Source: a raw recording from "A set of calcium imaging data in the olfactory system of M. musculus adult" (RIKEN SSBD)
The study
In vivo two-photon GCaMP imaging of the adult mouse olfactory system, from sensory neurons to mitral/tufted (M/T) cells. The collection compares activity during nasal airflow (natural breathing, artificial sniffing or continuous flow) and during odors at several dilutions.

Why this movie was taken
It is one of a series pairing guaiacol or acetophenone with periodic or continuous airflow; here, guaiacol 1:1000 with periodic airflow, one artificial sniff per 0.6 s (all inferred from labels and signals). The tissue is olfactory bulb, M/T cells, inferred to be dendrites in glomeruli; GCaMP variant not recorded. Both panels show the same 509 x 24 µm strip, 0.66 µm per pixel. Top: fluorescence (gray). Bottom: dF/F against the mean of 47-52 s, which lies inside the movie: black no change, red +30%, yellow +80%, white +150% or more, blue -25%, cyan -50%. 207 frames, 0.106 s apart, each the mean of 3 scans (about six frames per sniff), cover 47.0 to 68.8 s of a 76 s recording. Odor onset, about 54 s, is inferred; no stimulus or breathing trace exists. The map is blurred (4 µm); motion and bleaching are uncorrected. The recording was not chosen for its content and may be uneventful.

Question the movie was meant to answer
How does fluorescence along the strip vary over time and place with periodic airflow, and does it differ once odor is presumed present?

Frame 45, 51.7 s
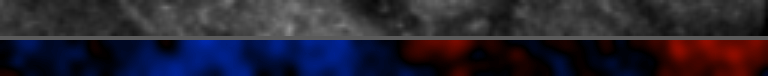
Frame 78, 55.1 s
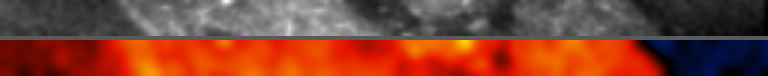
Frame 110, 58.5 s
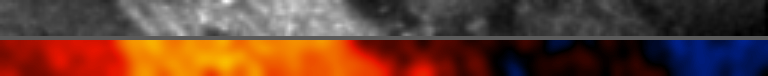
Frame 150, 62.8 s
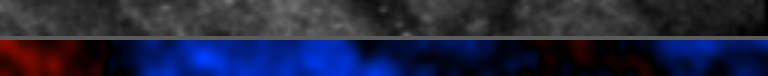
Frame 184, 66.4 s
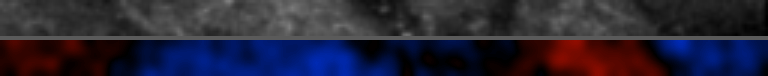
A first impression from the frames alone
Three neighbouring glomerular territories lose, or keep, the odor response on three different schedules. Frames: all three territories surge on the first odor sniff. The middle's large response then lasts about one sniff, the smaller territory's fades over about three, and the bright tufts still reach about 100-110% on the tenth. All receive the same air stream, so a changing odor concentration alone does not easily explain three schedules, although a concentration overshoot combined with different receptor affinities could. Inference: receptor-specific adaptation, presynaptic depression or recruited lateral inhibition are the alternatives. The middle is notable because its odor response nearly vanishes while its airflow rhythm survives.

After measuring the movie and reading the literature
Neighbouring smell glomeruli fade or persist over sniffs
During ten pulses of the odor guaiacol, in three of three recordings of one strip of mouse olfactory bulb, one patch answered the last pulses at about 80-85% of its first response while two neighbouring patches lost most of theirs within two to three pulses.

The test that would decide the cause, a measured odor concentration with sensory-axon recording, cannot be run here. What follows is seen; the mechanism is untested.

In three of three guaiacol recordings of one strip, ten odor pulses give two kinds of behaviour. The bright tufts keep 79-83% of their first-sniff response. The upper middle glomerulus falls to 7-12% and the smaller territory to 1-30%. The colour map and the gray panel, decoded independently, agree. The first reader was right about this contrast, but not about three ordered schedules. With equal alignment the middle and smaller territories decline with similar time constants of one to two sniffs; my own earlier ordering depended on a one-frame lag and is withdrawn. Six frames per sniff cannot settle it.

The first reader also held that the middle loses its odor response and keeps its airflow rhythm. The tonic response does nearly vanish, and what remains could be scatter, since the dark gap beside the bright tufts rises more. The rhythm, however, is smaller and phase-shifted during late odor in two of two periodic recordings and recovers afterwards. With continuous airflow the middle still beats with the odor. A small odor beat therefore persists. I tested whether odor and airflow beats simply add. They do so approximately in the middle and smaller territories with guaiacol, but not in the middle with acetophenone and not in the bright tufts, so no general rule is claimed.

With acetophenone 1:100, in three recordings, the middle keeps 32-50%. The schedule thus changes with the stimulus, although odor and dilution changed together. It is not wholly fixed: the smaller territory kept 0.50-0.52, 0.29 and 0.09-0.10 in three acetophenone recordings, and the bright tufts kept only 0.70 in one.

I infer adaptation specific to glomerulus and stimulus, at about 60%. The bright tufts dip below baseline after odor in six of six recordings, and in acetophenone the rightmost area moves from suppression to excitation while the middle declines. An early concentration overshoot remains possible at about 25%, because in guaiacol every excited territory declines after the first pulses and a saturated bright glomerulus would hide a fall.

Blur, averaging and the short excerpt could alter small tau or phase differences, but not the contrast between an 80% and a 10% residue in the same frames.

The nearest paper opened, PMC8059884, shows sustained, adapting and facilitating signals on M/T dendrites that differ by glomerulus and odor. This strip is a repeatable further case. The likely source paper, Iwata et al. 2017, could not be read and may show it.

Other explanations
1. Early concentration overshoot with static glomerular curves, about 25% as main cause, and a contribution is quite possible. For: shared decline in guaiacol; similar drops of the small territory on the second pulse with continuous flow (52 to 18, 109 to 47); a saturated bright glomerulus would hide a fall. Against: post-odor undershoot and the rising right area require history or a non-monotone curve. Not excluded.

2. Recruited lateral or feedback inhibition as main cause, about 12%. For: rightmost area is suppressed at odor onset in 6 of 6 movies. Against: no input recording here; published paired glutamate/calcium imaging mostly matched input and output.

3. Motion, bleaching, saturation, splice, about 2%. Against: opposite behaviours side by side, fixed boundaries, agreement of 3 of 3 trials and of both panels.

4. Scatter from the bright tufts. It can account for all of the middle's late tonic residue, but not its first-sniff peak. It does not explain the middle's late beat by phase: about 2 rad away from the bright tufts.

5. Indicator nonlinearity could flatten the bright territory; untested.

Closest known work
PMC8059884 (passages read). Nearest. Same: glomerular signals on M/T dendrites are sustained, adapting or facilitating over successive inhalations, differ among glomeruli for one odor and among odors for one glomerulus, and adapt more at high concentration; M/T calcium matches glutamate input. Differs: mainly glutamate imaging, other odors, no continuous-airflow control found in passages read. Left as new: only this odor and strip.

PMC8474650 (passages read). Heterogeneous adaptation of M/T glomerular output; across repeated presentations 6 s apart.

PMC4672005 (passages read). M/T spikes change abruptly after the first sniff, mimicking lower concentration; awake mice.

PMC6397952 (passages read). History-dependent concentration-change responses, with PID.

PMC6597857 (passages read). Artificial inhalation, clean-air responses by cell type.

PMC13116878 (passages read). Cites the likely source for airflow responses in about 50% of glomeruli (axons) and 80% (M/T dendrites).

PMC4585128 (abstract only). Habituation attributed to reduced peripheral input.

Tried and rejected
- My first reading that the small territory fades faster than the middle: withdrawn, since it came from giving it a one-frame lag.
- General linear addition of odor and airflow beats: came out against in the middle with acetophenone and in the bright tufts and far left.
- Could the projection, averaging or excerpt create it? The map is blurred by 4 um, each frame averages 3 scans and there are about 5.7 frames per cycle, so single peaks and phase have sampling error, and small tau differences are not trustworthy. Sustained versus fading remains in cycle means, sub-regions and the gray panel. The 47-52 s baseline is inside the excerpt and set under airflow, and the detector offset is not subtracted, so absolute percentages are approximate. Slow behaviour outside 47-68.8 s is unseen.
- Clipping: the acetophenone middle touches 150%; the gray panel gives the same slow decline.
- Acetophenone middle tau values range from 2.3 to 15.4 with alignment and were not used.
- Overshoot: disfavoured, not refuted.

